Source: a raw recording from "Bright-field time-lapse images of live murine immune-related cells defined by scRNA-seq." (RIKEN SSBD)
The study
The depositors filmed single live mouse cells in bright field, then isolated each with an automated cell picker and profiled it by single-cell RNA sequencing, which gave its type. One set covers three cell lines (T cell, leukemia, hematopoietic progenitor); another covers primary CD4+ T, CD8+ T and B cells from blood.

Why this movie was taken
It is one of many recordings pairing a cell's appearance over time with its sequencing-defined type. This cell was assigned to the leukemia line; the three lines were apparently imaged as a mixture (inferred from the file name). No treatment, stimulus or control is recorded; medium, temperature and substrate are unknown. Single greyscale panel, transmitted light, 20x objective, one focal plane, no reporter: brightness is optical contrast and depends on focus. 30 frames, 1 min apart, 0 to 29 min. The field is 32 x 32 µm, enlarged 4x by bicubic interpolation (0.08 µm per pixel as shown; original 0.32 µm), with fixed contrast and no frames dropped or averaged. The crop appears re-centred on the cell, so travel across the dish cannot be read.

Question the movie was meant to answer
What do the shape, outline and internal texture of a single cell of this type look like over 29 min, and do they change?

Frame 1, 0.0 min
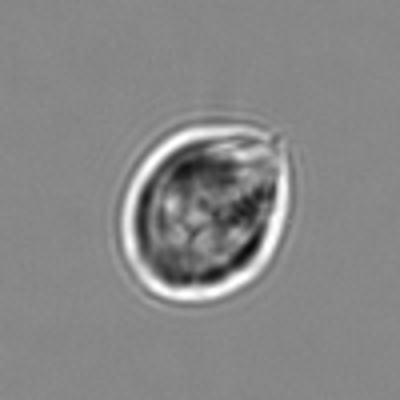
A single mouse leukemia-line cell is holding a polarised, teardrop shape: most of its body is smoothly rounded and about 13 µm across, but one end draws out to a corner. Blood-lineage cells like this usually grow in suspension. Their shape reflects a balance between the actomyosin cortex, a thin contractile layer under the membrane that rounds the cell up, and local actin assembly or membrane attachment that pushes or pulls part of the edge outward. In leukemia cells generally, a large nucleus fills much of the volume, with mitochondria and vesicles packed into the remaining cytoplasm.

Here the interior is coarsely mottled, with a rounded mass set away from the point that is probably the nucleus, and a cluster of dark granules, perhaps mitochondria or vesicles, between it and the pointed end. Without labels, and with contrast that depends on focus, I can't confirm either identity. The refractile margin, thin and interrupted only around the point, and the textured contents fit an intact cell, and I see no rounded blebs or division furrow.

The point could be a small protrusion, a trailing tail or an adhesion to the dish; one frame cannot separate these. The next 29 min, with no recorded stimulus, will test whether this polarity persists, turns or relaxes, and whether the organelles rearrange with it.

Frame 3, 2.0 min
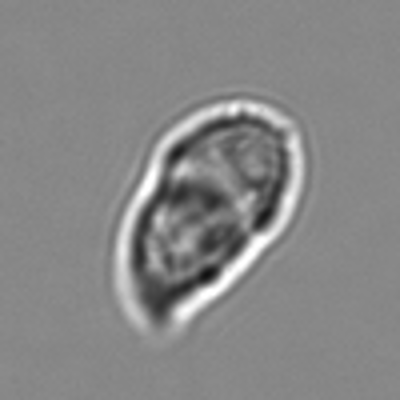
The cell is actively remodelling its cortex, and within two minutes its taper has switched ends. By 1 min the original point has been absorbed into a rounded edge while the opposite end draws out. By 2 min the cell is about 20 µm long, up from roughly 16, with a broad lobe where the point was, a shallow waist and a narrow, faint-edged tip opposite. A bright streak still marks the old point at 1 min, which favours reshaping in place over the cell simply rolling around.

This speed suits amoeboid shape change, in which actin assembly or cortical pressure pushes out one region while myosin contracts another. The cell is stretching both ways rather than travelling: measured against the fixed faint background, the broad lobe extends by about 3 µm and the tapered end by about 1.5 µm between 1 and 2 min, while the centre shifts only about 1 µm. Which end is the front is therefore still undecided. Dark, coarse texture now lies mostly behind the waist, with paler contents in the broad lobe, as if cytoplasm has flowed there. The waist is shallow and the ends unequal, so division is unlikely.

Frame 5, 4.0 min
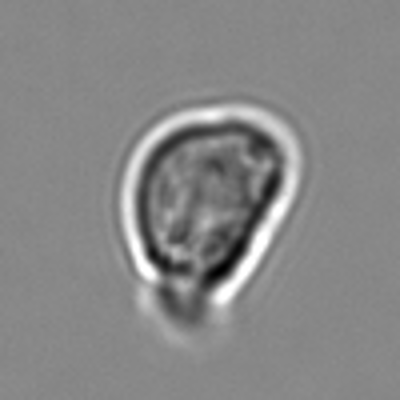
The cell has begun to crawl, with the narrow end leading. Against the fixed background its centre moved about 2.7 µm in the minute to 3 min and about 5 µm in the next, both times toward the end that was tapered at 2 min. By 3 min that end had rounded and advanced about 2 µm, while the broad lobe opposite narrowed to a faint-edged point and the cell bent inward along one flank. By 4 min the leading edge had gone forward another 5 µm behind a pale, low-contrast protrusion about 4 µm long, and the trailing edge had been drawn in by a similar distance, absorbing the point and straightening the bend.

The point at 3 min is therefore best read as a tail being pulled in, and the pale tip at 4 min as a leading protrusion. It lacks coarse granules, and dark material partly crosses its base. That could be a bleb, where pressurised cytoplasm bulges past a weakened cortex, or a thin actin-driven pseudopod; out-of-focus blur could mimic either. Contraction at the rear may be driving contents forward, but nothing here reports myosin or actin. The vanished waist further argues against division.

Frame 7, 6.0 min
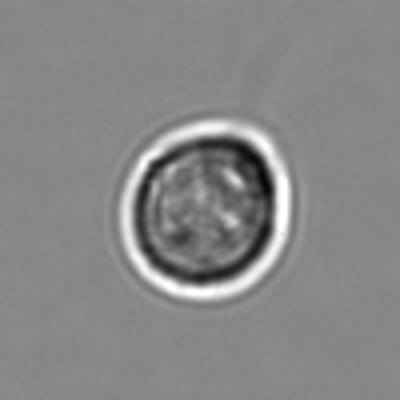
The cell finishes its run and then relaxes into a nearly round shape. In the minute to 5 min it moved about 6.5 µm, the fastest step so far: the leading edge went forward about 6 µm, beyond where the pale protrusion's tip had been, and the rear was drawn in by about 7 µm. The body has therefore moved up into the protrusion at least as much as the protrusion was withdrawn. What remained in front at 5 min was a finger about 2 µm long beside a small corner lobe, with sharp lines separating that lobe from the body. By 6 min the lobe, lines and finger were gone, the cell had nearly stopped, and its outline measured about 14 µm across.

Behind it, a faint, blurred strand now lies across ground that the cell body covered at 3 and 4 min. It is probably a retraction fibre or other membrane left by the rear; migrating cells in general leave such fibres in their wake [PMC9786993]. It could also be debris uncovered by the move.

The internal lines at 5 min could be old cortex at the base of a bleb, overtaken by the body, but a membrane fold could look similar. The dark granules are now more evenly spread. Even tension around the cortex would explain the rounding, and mitotic rounding is a poorer fit straight after a crawl.

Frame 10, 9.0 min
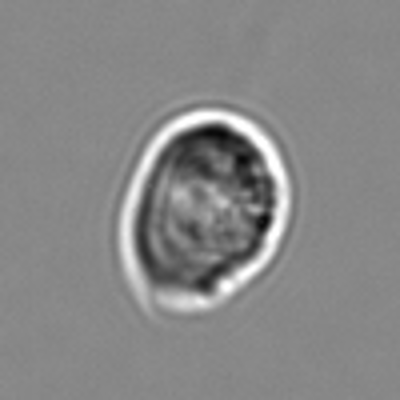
The cell broke out of its rounded state almost at once, but it now rocks back and forth instead of crawling. By 7 min one side bulged into a blunt corner with dark material beneath it. That corner faces the faint strand left behind the cell, so it may have been pulled as well as pushed. By 8 min the corner had rounded off and the body had moved about 2 µm back toward the strand, whose dark, spot-like part keeps its place on the dish. At the far end a pale, frilly extension about 4 µm long appeared, where the dark rim was interrupted. Its tip lies about where the cell's edge had been at 7 min, so much of this extension is membrane left in place as the body drew back, not new outward growth.

The irregular, folded edge looks more like thin ruffled or slack membrane than a smooth bleb. By 9 min the extension had compacted into a shallow lobe with a sharp line across its base and a thin spike at one corner, probably a membrane fold or retraction fibre, while the body moved back about 1.5 µm, partly toward it. Dark granules stayed in the body and now crowd along a flank away from the lobe, suggesting either that the cytoplasm is being redistributed or that the cell has turned or shifted in focus. This quick return to shape change makes mitotic rounding less likely.

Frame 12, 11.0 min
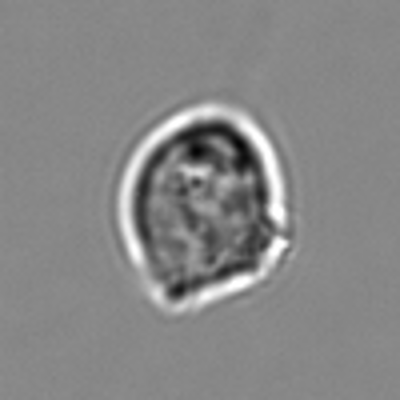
The cell moves up into its shallow lobe, and the same end stays irregular while the opposite one remains smoothly rounded. Between 9 and 10 min the centre advanced about 2.5 µm toward the lobe, the far edge followed by 2 to 3 µm, and the lobe gave way to a beaded edge with short, roughly parallel striations just inside it, spaced about 1 µm apart. Because that edge did not draw back, the beading is not simply a product of retraction. Slack membrane wrinkling as the cortex contracts beneath it would explain it, though a row of small actin-rich ruffles could look alike at this resolution.

By 11 min the edge has drawn in by about 1 to 2 µm over much of its length and flattened into a nearly straight face, while the centre slipped back about 1.3 µm. A small spike beside a break in the rim marks the adjoining flank, suggesting that folding or protrusion has shifted sideways. The cell remains about 17 µm long, so these are small, local adjustments compared with its earlier crawl. The granules crowded at the flank appear more central by 10 min, beside a transient dark disc, perhaps a nucleolus or vacuole; turning or focus change could explain both.

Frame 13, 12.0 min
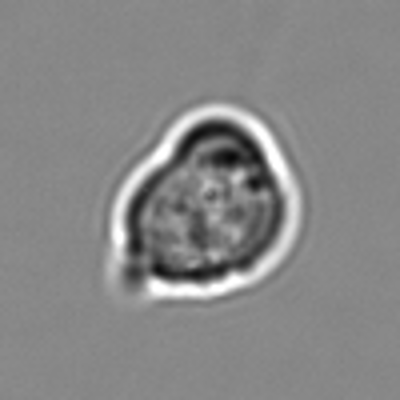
The cell turned by roughly 20 to 30° and reshaped as it turned, while its centre moved less than 1 µm. Two dark bodies near the smooth end and the dark-tipped corner at the irregular end all shift by a similar angle in the same direction, which fits turning of the whole cell better than separate organelle movements.

Turning alone cannot explain two changes. The smooth end has narrowed into a dome with a new inward bend on one flank, probably where the actomyosin cortex tightened or the flank folded. Meanwhile the dark-tipped corner has become a small, blurred protrusion that interrupts the rim and reaches about 3 µm beyond the previous edge, perhaps a bleb or pseudopod partly out of focus. The side spike is gone and its break has closed, so that extension was brief. The dome and corner now lie at opposite ends of the cell, the dome on the side of the faint strand. A one-sided bend is not a division furrow.

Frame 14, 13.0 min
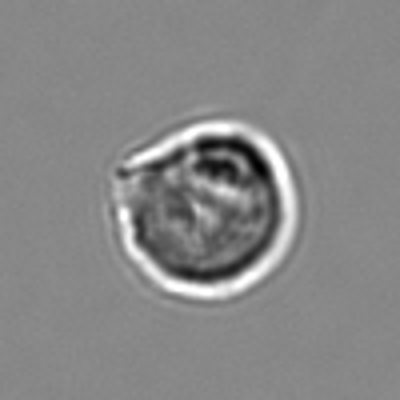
The cell has lurched about 3.6 µm away from its faint trailing strand, the largest step since its early run. The dome at the strand side was drawn in by 3 to 4 µm, while the opposite side moved out by about 2 to 3 µm, so the dome behaved as a rear being pulled up and the body advanced toward its new corner. The outline is now rounder, about 14 µm across, and the lower corner has been absorbed as the body moved past it. The strand runs back about 10 µm from the cell to a dark spot that has kept its place on the dish.

A sharp, dark-tipped corner juts from the flank that was bent inward. The edge leading to it is nearly straight, and just below the tip the rim is faint and broken for about 3 µm, with pale material behind it. This may be a thin actin-driven fold or early pseudopod; a weakened patch of cortex or an out-of-focus edge could look similar.

Turning in the image plane alone does not explain the change: the corner would have had to swing by more than 60°, yet the dark material near the old dome stayed close to its place, though it reshaped into an arc. Rolling out of plane remains possible.

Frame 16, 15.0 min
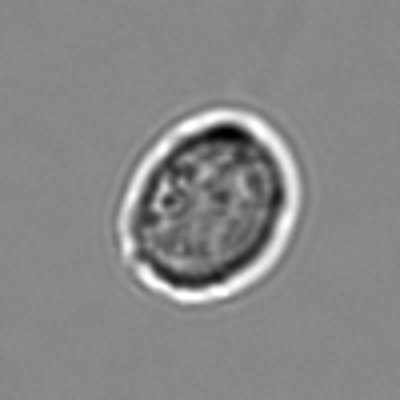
The cell evened out its cortex and then stretched again without putting out a large protrusion, while creeping back toward its strand by about 1.3 µm per minute. By 14 min the sharp corner had gone and the outline was nearly round, about 14 µm across. Its side of the cell drew back by only about 2 µm, so the corner was taken up as the body retreated; a short-lived fold or pseudopod fits this better than a firm attachment to the dish. By 15 min the cell is an oval of roughly 16 by 13 µm with smooth flanks, so uneven tension around the whole cortex may be squeezing it lengthwise, although tilting of an already unequal body could look similar.

A small break in the rim appears at 14 min and remains, slightly shifted, near one end of the oval, perhaps a membrane crease or tiny ruffle. Inside, the dark band with its bright border, still compact at 14 min, is no longer distinct, but a thick dark cap remains at the same pole, facing the strand, and separate dark granules now lie along one flank. Some of the dark material may therefore have stayed put, pressed against the cortex, while other organelles dispersed or rolled into focus.

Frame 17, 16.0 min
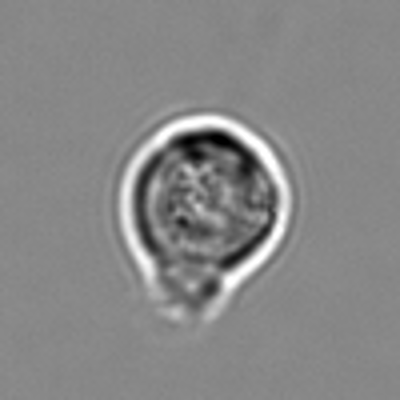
The cell ends its quiet spell by narrowing into a teardrop, with a body about 14 µm across and a pale extension about 4 µm long on a base about 6 µm wide. Measured on the dish, the tip lies less than 1 µm beyond the cell's edge at 15 min, while the flanks beside it drew in by about 2 µm and the body moved about 1.3 µm away. The extension is therefore largely part of the cell left in place as the rest contracted and retreated, and resembles a tail more than a front.

The dark rim is interrupted across that base and the tip is faint and open-edged, so the cortex there has probably weakened or lost its hold on the membrane. The straight, converging flanks suit tension drawn toward this site. Local adhesion or slow actin assembly could be holding the tip; blur leaves thin pseudopod, bleb and tail unresolved.

The rim break seen at 15 min is gone and may have been the starting point, but it lay roughly 45° around the cell; turning may explain part of that offset. A dark spot about 1.5 µm wide lies inside the extension, either an organelle carried in with cytoplasm or a membrane fold. The single, unequal extension does not look like division.

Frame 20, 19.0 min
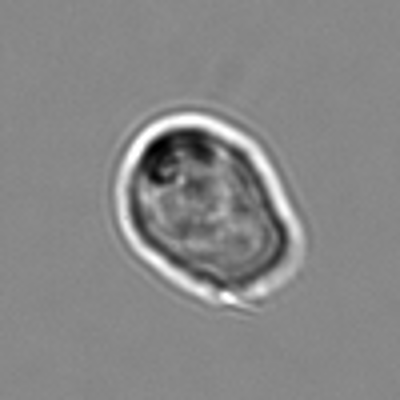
The cell draws in its extension while backing toward the strand, then pushes out on a neighbouring flank. From 16 to 18 min the centre moved about 4 µm toward the strand, so the extension trails behind the moving body. By 17 min it had compacted into a beaded edge about 6 µm wide, probably membrane wrinkling as the contracting cortex pulled it in, and by 18 min that edge had come up by about 3 µm more. The cell was then nearly round, about 13 to 14 µm across, with a sharp spike roughly 3 µm long at one corner, perhaps a retraction fibre or a membrane fold.

By 19 min it had lengthened to about 17 by 13 µm, and a broad, faint-edged lobe beside a thin spike had advanced about 3 µm over new ground. The centre followed by about 2.3 µm, so this lobe, unlike the trailing extension, is a true protrusion.

Dark material has stayed near the opposite end and thickened into a curled cluster, while the rest of the interior looks smoother. Organelles may be gathering away from the irregular side, giving a loose polarity, although focus could exaggerate this. If the spikes are one structure, it and the cluster shifted in opposite senses from 18 to 19 min, so in-plane turning alone cannot explain the change.

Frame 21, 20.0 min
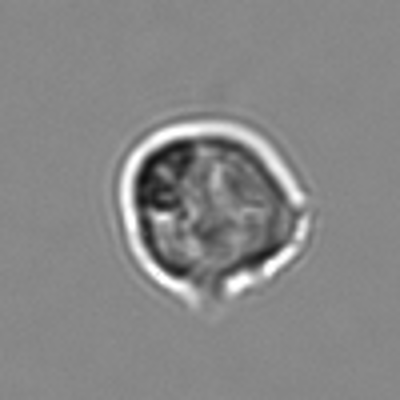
The cell draws up into a more compact body about 14 to 15 µm across and moves about 2.6 µm back toward its strand. The broad lobe's edge and the flank below it come in by about 2 to 3 µm, while the side nearest the strand moves out by up to about 3 µm, so the lobe is taken up by a shift of the whole body. Where the lobe bulged there is a nearly straight, beaded edge about 8 µm long, resembling the edges at 10 and 17 min, which again suggests slack membrane folding over a contracting cortex.

The cell's irregular side now yields at two corners at once. At one end of the beaded edge, near the former spike, the rim opens for about 3 µm under a faint tip; at the other, a sharp corner has a gap of about 1 µm. These could be small protrusions with weak cortex or thin actin support, or out-of-focus folds.

The dark cluster keeps its hooked form, now more open, and sits about 30° further round. The sharp corner may be the lobe's old shoulder turned the same way, but the wider opening lies the opposite way from the spike, so turning alone cannot explain it. The cluster remains largely away from the irregular face, supporting a loose polarity.

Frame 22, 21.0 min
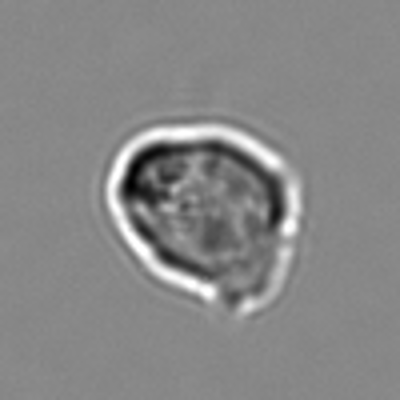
The cell has bulged out again on its active side. The beaded face between the two open corners has swollen into a pale lobe about 3 µm deep on a base about 6 to 7 µm wide. The whole cell has stretched to about 17 by 13 µm. The dark inner rim stops at both shoulders of the lobe, and the lobe's edge is fainter and smoother than elsewhere. The cortex there has probably weakened, letting pressurised cytoplasm unfold the wrinkled membrane; actin assembly could also contribute.

The two corner gaps remain on either side of the lobe but have drawn closer, from about 10 to 7 µm apart. They moved in opposite senses while the dark cluster hardly turned, so this is reshaping rather than in-plane rotation. Shallow dents on both flanks suit squeezing by actomyosin.

The lobe holds few coarse granules, while the cluster, less clearly hooked, stays at the opposite end. This strengthens the loose polarity seen since 18 min, although focus may still affect the texture.

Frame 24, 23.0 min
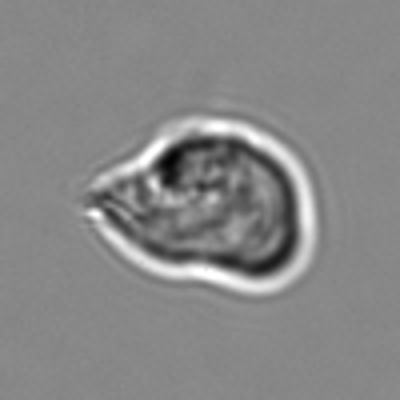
The cell pushes out both corners beside its lobe, then sends its activity to a different part of the cortex. By 22 min the swollen face looks sunken, with an inward curve and its dark rim restored. Measured on the dish, the middle of that face moved by less than about 1 µm, while the corners on either side advanced by about 2 to 3 µm and the body followed by about 1.6 µm. The cortex has therefore probably reassembled under the lobe and held it in place while small, faint-edged protrusions grew at the corners, now about 10 to 11 µm apart, up from 7.

By 23 min this side was smoothly rounded, with the corners drawn in by about 1 to 2 µm. The cell had become a teardrop about 19 µm long, its taper reaching about 4 µm over new ground to a frayed, open tip while the body moved only about 1 µm. The tip lies about 60° around from the nearer corner, farther than the dark cluster shifted, so in-plane turning alone doesn't explain it; rolling remains possible. Lines along one flank of the taper are probably stretched membrane folds or granules drawn into it.

Dents near the neck and on the opposite flank suit cortical squeezing. The cluster now sits beside the active end, so the loose polarity seen since 18 min, with dark material opposite the active side, was temporary.

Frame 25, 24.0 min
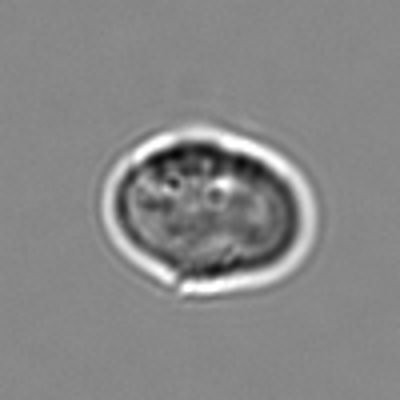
The cell has pulled its tapered end fully back within a minute, turning the 19 µm teardrop into a smooth oval of about 17 by 13.5 µm. The frayed tip is now a rounded pole with a continuous dark rim, and the lines in the taper have gone, so the cortex has probably closed under the tip and drawn its contents back. This speed argues against firm attachment to the dish at the tip.

The flank that was dented has filled out, as if squeezing relaxed there, but a sharp step in the rim with dark, beaded material beside it remains close by. This is probably slack membrane folded during the recoil, or the start of a new opening.

The compact dark cluster has spread along the opposite flank, and two ringed dark discs about 1 µm wide have appeared below it, perhaps vesicles or droplets. Flowing cytoplasm may have dispersed the organelles, but rolling or refocusing could reveal different ones.

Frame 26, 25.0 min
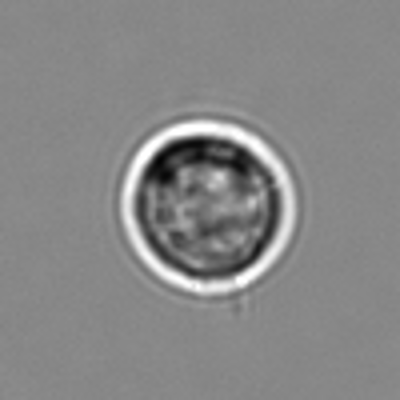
The cell has rounded up again, evening out its cortical tension. Within a minute the 17 by 13.5 µm oval has become a nearly perfect circle about 14 µm across, with an almost unbroken rim. Similar rounded states at 6, 14 and 18 min each gave way to new shape change within a minute or two, so this is probably another pause between contractions rather than mitotic rounding. The projected area is roughly 15% smaller, most simply because the cell now stands taller.

The step in the rim and the beaded material beside it are gone, so that site did not develop into a visible large opening; its slack membrane was probably taken up. A slightly flattened, fainter stretch about 3 µm long remains nearby, with a faint wisp outside that may be a fine membrane thread or unrelated material.

Dark material stays along the same flank, now as a thick crescent, which argues against much in-plane turning. It may be organelles crowded between nucleus and cortex. The two ringed discs have vanished, so they were probably only briefly in focus.

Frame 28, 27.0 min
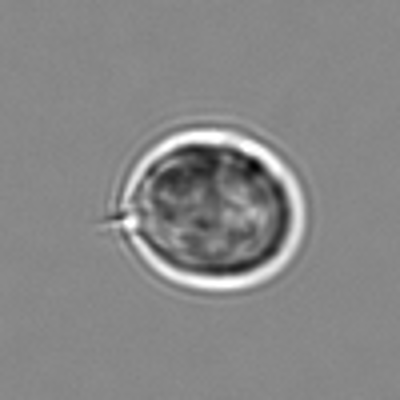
The cell holds its rounded state through 26 min, then draws into a slight egg shape by 27 min, about 14.6 by 13 µm, without putting out a large protrusion. It keeps creeping by about 1 µm per minute. At 26 min a tiny tuft sits over a rim gap of about 1.5 µm, roughly 45° round from the earlier wisp. By 27 min that site has closed, and a bright-based spike, nearly 3 µm long, marks the narrow end almost opposite. The dark inner rim is interrupted there and the flanks converge, suggesting local tension on a membrane fold, filopodium or retraction fibre. A thread anchored to the dish could also pull the end out, but the cell's centre moved mostly across the spike's axis, not along it, so no such pull is shown.

The dark patch at the other shoulder hardly moved between 26 and 27 min, so in-plane turning cannot carry one spike across the cell.

Two dark lines, about 4 µm long, crossed the interior only at 26 min, perhaps nuclear or surface folds; by 27 min the crescent had thinned and broken up. Organelle dispersal or a focus change could explain that.

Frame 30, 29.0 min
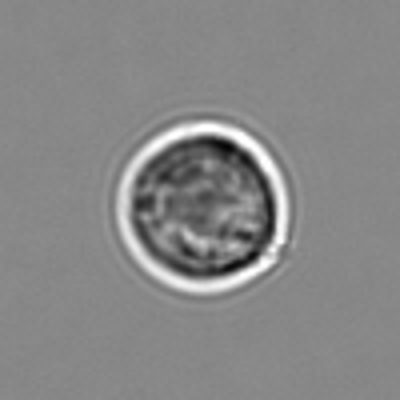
The cell ends the recording rounded, with its latest activity reduced to one small opening. By 28 min the spike was gone and the cell's centre had moved about 1.9 µm toward the end that bore it, whose edge advanced about 2 µm, while the dark shoulder patch kept its place in the cell. The fine extension was therefore probably taken up as the body moved into it, not carried away by turning. The body became an uneven oval about 15.5 by 13 µm, with beaded, probably folded membrane at that shoulder and a rim step on the opposite flank. By 29 min cortical tension had evened out into a circle about 14 µm across, and the centre had slipped back about 1.2 µm.

The step, a dark disc and a dark streak all shifted roughly 20 to 30° in the same sense, so the cell probably turned as it rounded. The final rim gap, 1 to 2 µm wide, is then likely the old step, perhaps a crease or incipient protrusion.

The disc and streaks resemble features from 24 and 26 min, suggesting that some lasting contents move in and out of focus. Over 29 min the cell crawled out once, turned back and finished about 5 µm from where it began, without dividing. It kept a front and rear clearly only during the early run; what drives the switches remains unknown.

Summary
This leukemia-line cell crawled briefly, then stayed nearby, repeatedly deforming and rounding up without dividing. In blood cells generally, a contractile actomyosin cortex rounds the cell, while weak cortex or local actin assembly lets the edge extend. The same balance probably operates here, though neither protein was labelled.

The cell began as a teardrop and had stretched to about 20 µm by 2 min. From 2 to 5 min it moved about 14 µm with its narrow end leading, at up to 6.5 µm per minute; a tail drew in behind and a pale protrusion led at 4 min. A faint strand appeared behind it, and one dark spot on the strand kept its place on the dish from about 7 to 24 min, so this is probably a retraction fibre or other material left on the dish. The cell then rocked back and forth, lurched 3.6 µm away from the strand by 13 min, and afterward crept back until the spot disappeared beneath it at 25 min. It ended about 5 µm from its start.

Not every extension was a front. The pale tips at 8 and 16 min hardly advanced over the dish while the body drew away, whereas the lobes at 19 and 21 min and the taper at 23 min reached new ground. The cell was nearly round at 6, 14, 18, 25–26 and 29 min.

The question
Shape and outline clearly change: this cell ranges from a circle about 14 µm across (25 and 29 min) through ovals (15 and 24 min) to elongated and teardrop forms up to 19–21 µm long (2–4 and 23 min). Its edge varies from smooth to beaded, spiked or locally open. It also travels, which the fixed faint background reveals although the view follows the cell.

The interior is coarsely mottled throughout, with dark granules, clusters and crescents that rearrange, as at 9, 19–23 and 27 min. How far organelles really moved is unclear, because rolling and focus also alter the texture.

The movie cannot say what is typical of this line. Of three other leukemia-line cells from the same dataset, one stayed nearly round and in place, while two were more elongated and motile than this one, one of them with a pointed tail and trailing thread. One T-line cell and one progenitor-line cell stayed close to round. So few cells show a wide range within the leukemia line but cannot separate the types.

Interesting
1. A strand left behind, and a return to it (5–25 min). The cell moved as far as about 10 µm from the stationary spot at 13 min, then came back. An elastic tether could have pulled it, but it may simply have wandered. I'm confident of the strand and the return, not of any pull. Cutting the strand, with membrane and adhesion labels, would test it.

2. Beaded edges (10, 17 and 20 min). Slack membrane may fold there. At 17 min the edge followed withdrawal of an extension, but at 10 min it formed as the body advanced; the beaded face at 20 min swelled into the lobe at 21 min. I'm moderately confident of the sequence, less so of folding. Models of bleb retraction also predict wrinkles when the cortex shrinks faster than the membrane [PMC4632591]. Fast, high-resolution imaging with membrane and actin labels would test it.

3. Recurring round pauses. The cell returned to about 13–14 µm across, then usually deformed again within one or two minutes. This could reflect cycles of cortical contraction and yielding. I'm confident of the returns, but not of any regular rhythm. Imaging every few seconds with a myosin reporter, with and without myosin inhibition, would test it.

4. Dark material opposite the irregular side. It lay mostly toward the strand side from about 14 to 19 min and opposite the irregular face until 22 min, then beside the new taper at 23 min. Organelle position may follow shape and not set the front. My confidence is low, given rolling and focus. Three-dimensional imaging with nuclear, mitochondrial and centrosome labels would test it.

